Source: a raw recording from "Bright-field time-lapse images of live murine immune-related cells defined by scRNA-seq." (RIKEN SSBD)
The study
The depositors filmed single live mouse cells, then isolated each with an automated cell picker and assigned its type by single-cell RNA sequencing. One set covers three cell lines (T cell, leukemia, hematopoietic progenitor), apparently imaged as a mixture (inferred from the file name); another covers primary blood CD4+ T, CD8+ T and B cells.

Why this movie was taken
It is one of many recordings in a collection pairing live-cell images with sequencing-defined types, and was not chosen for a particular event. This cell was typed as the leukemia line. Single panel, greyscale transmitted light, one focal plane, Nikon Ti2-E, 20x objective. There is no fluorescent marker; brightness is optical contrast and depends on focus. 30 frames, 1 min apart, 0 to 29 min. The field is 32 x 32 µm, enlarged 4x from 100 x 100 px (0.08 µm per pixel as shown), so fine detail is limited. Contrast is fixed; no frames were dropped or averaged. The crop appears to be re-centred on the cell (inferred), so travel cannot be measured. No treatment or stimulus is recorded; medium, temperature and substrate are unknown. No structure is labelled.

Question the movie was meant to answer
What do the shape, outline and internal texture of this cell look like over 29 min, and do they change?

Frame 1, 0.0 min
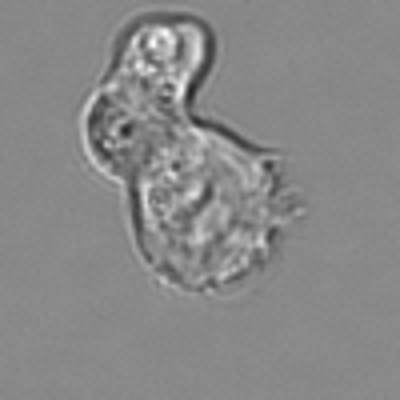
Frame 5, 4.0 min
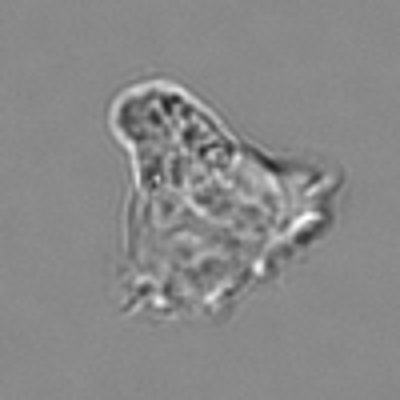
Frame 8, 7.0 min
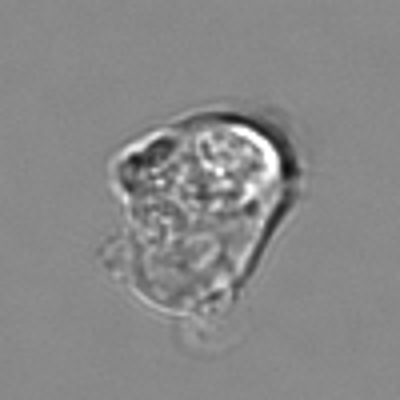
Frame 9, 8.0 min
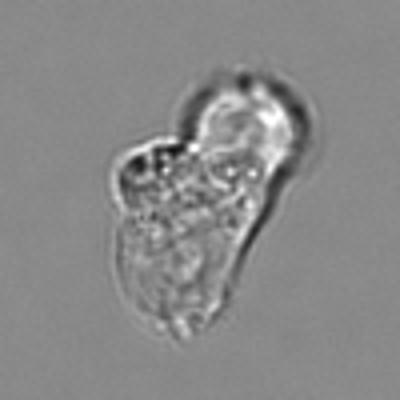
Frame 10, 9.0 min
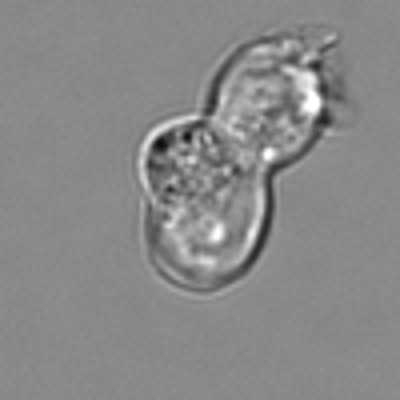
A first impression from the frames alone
Three discarded lobes are withdrawn around the same granular hinge. Frames: the same three-part layout recurs, with a distal lobe, a granular lobe and a main body. At 0 min the distal lobe shrinks to a remnant by 1 min and is gone by 2 min. At 10 min a pale distal lobe is gone by 11 min. At 24 min a granule-poor ball shrinks at 25 min and is gone by 26 min. Each time the granular lobe sits at the bend and the main body becomes the sole large compartment. Inference: the cell may change direction by draining an abandoned front past a fixed granular pivot, and the 0 min lobe may be the front of a cycle that began before recording. This links events the notes treat separately. Overlap by the taller body could mimic draining, especially at 10-11 min.

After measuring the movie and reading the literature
Leukemia cell withdraws lobes beside its granular rear
In one crawling mouse leukemia cell, three lobes beyond a granule-filled knob disappeared in turn, but only one of the three losses came with a clear change of travel direction, so a turning hinge is not shown.

The cell is a fast amoeboid crawler with a granule-filled knob. All three lobes reported to vanish beyond this knob do vanish, and two have clearly shrunk a minute before they go, the third by about a third. That is the seen part. It comes from one cell.

The proposal that the knob is a fixed hinge and that draining an old front turns the cell was tested by putting the re-centred crop back into field coordinates. The faint background registers matched frames far better than mismatched movies (peak at least 9.5 against at most 5.7), with failures only at longer lags and slow drift in a nearly still cell.

The results go mostly against one shared mechanism. In event 1 the cell runs one way, during and after, and the lobe is at its back; the knob moves 2-3 um per minute. In event 3 the upper lobe leads the cell, the knob jumps 5-7 um, then the lobe goes beside an almost still knob and the cell stalls. Only event 2 fits: a former front with a frilly edge is withdrawn, travel turns by about 118 degrees, and the knob stays within about 1 um per minute. So a former front is withdrawn in 2 of 3 events and a new course follows in 1 of 3. A fourth loss, at frames 17-18, was missed and is a rear cap.

Does the knob slow down specially when a lobe goes? Over the events as claimed, no clear difference (1.77 against 2.71 um per minute, p 0.15). Restricting to shrinking minutes gives p 0.036, or 0.069 when the order of steps is kept, but that restriction was chosen afterwards.

Whether the lobe's contents enter the body is untested. The outline does not change minute by minute as draining alone predicts: it grows by 20 um2 at frames 24-25 and falls by 20 um2 after the event 2 lobe has gone. Body thickening, overlap and focus are not separable in one plane. Empty ground where lobes had been argues against a fragment left behind, not against tucking.

Among five other movies, two leukemia cells withdraw lobes and none shows a granular hinge; one pulls in two arms with no knob. Withdrawal therefore does not need the knob.

The record reports none of this. Retraction of losing protrusions is known in dendritic cells (PMC7265309), and neutrophils often keep their rear and steer the front through a turn (PMC8595366). What remains is one suggestive turn in one cell. Labelled membrane, faster z-stacks and more cells would be needed.

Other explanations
1. Granular hinge used for turning. For: event 2. Against: event 1 has no turn and the knob moves 2-3 um/min; event 3 has a 5-7 um knob jump and ends in a stall; the knob is also slow with no distal lobe loss at frames 18-20 and 27-30; association tests above. About 13%.
2. Overlap or tucking under a taller body instead of drainage. For: one focal plane, dark rim, knob partly covered at frame 12, outline changes that do not match draining minute by minute. Against: the lobe gets smaller before it is lost in events 1 to 3. The empty sites do not exclude this, since a tucked lobe could move with the body, and two of the tests land on the body rim (frame 12 SD 20.5, frame 27 SD 24.1). About 10% as the main account of at least one event, most likely frames 11-12.
3. Shedding. Against: stepwise shrinkage; registered sites of events 1 and 3 are empty (SD 1.2-1.3 against 1.4 in background), and that of event 2 at frame 13 (1.1). A fragment carried out of the plane or under the cell is not excluded. Under 3%.
4. Two touching cells. For: narrow necks. Against: parts merge and re-form with a continuous outline. No membrane marker to test it. About 3%.

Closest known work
PMC7265309 (opened, passages), nearest: dendritic cells extend competing protrusions and retract the loser, with the microtubule organizing centre on the winning path. Same: one of several lobes is withdrawn. Differs: labelled cells in channels and pillars; no granular rear hinge.
PMC8595366 (opened, passages): polarized neutrophils often steer the front in a U-turn and keep their rear; reversals include stalling. Differs: optogenetics in channels.
PMC10553818 (opened, passages): competing stimulated sides in HL-60 cells, one wins. Differs: light-driven.
PMC5614560 (opened, passages): pseudopods grow in number and size at direction changes. Differs: lattice light sheet, no hinge.
PMC13503823 (not opened; search abstract): endo-lysosomes gather at the T cell uropod; a lead only.
Left as new: one turn in one leukemia cell with a nearly still granular knob beside the withdrawn front.

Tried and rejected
Travel being unmeasurable: wrong, background registration recovers it, within the limits stated. Debris check in plate10_59: usable frames agree to within a few px, other frames locked on to an edge response and were not used. Area as a drainage test: rejected, it rises or falls at the wrong minutes. Body contrast as height: SD rises (37 -> 55 -> 62, frames 25-27), but focus can do the same. Knob refinement is seeded by hand marks, so not independent. Knob marks at frames 4-8 and 13-16 are less certain and enter the permutation test. Frame 23 lobe is cut by the crop edge and was excluded.

Could processing have made it? No averaging or frame dropping is recorded. Enlargement and fixed contrast cannot make lobes of 40-70 um2 vanish. Re-centring hides travel (corrected), the crop cuts frames 17, 18, 23 and 24, and the single plane can mimic draining. 1 min sampling hides what happens between frames.

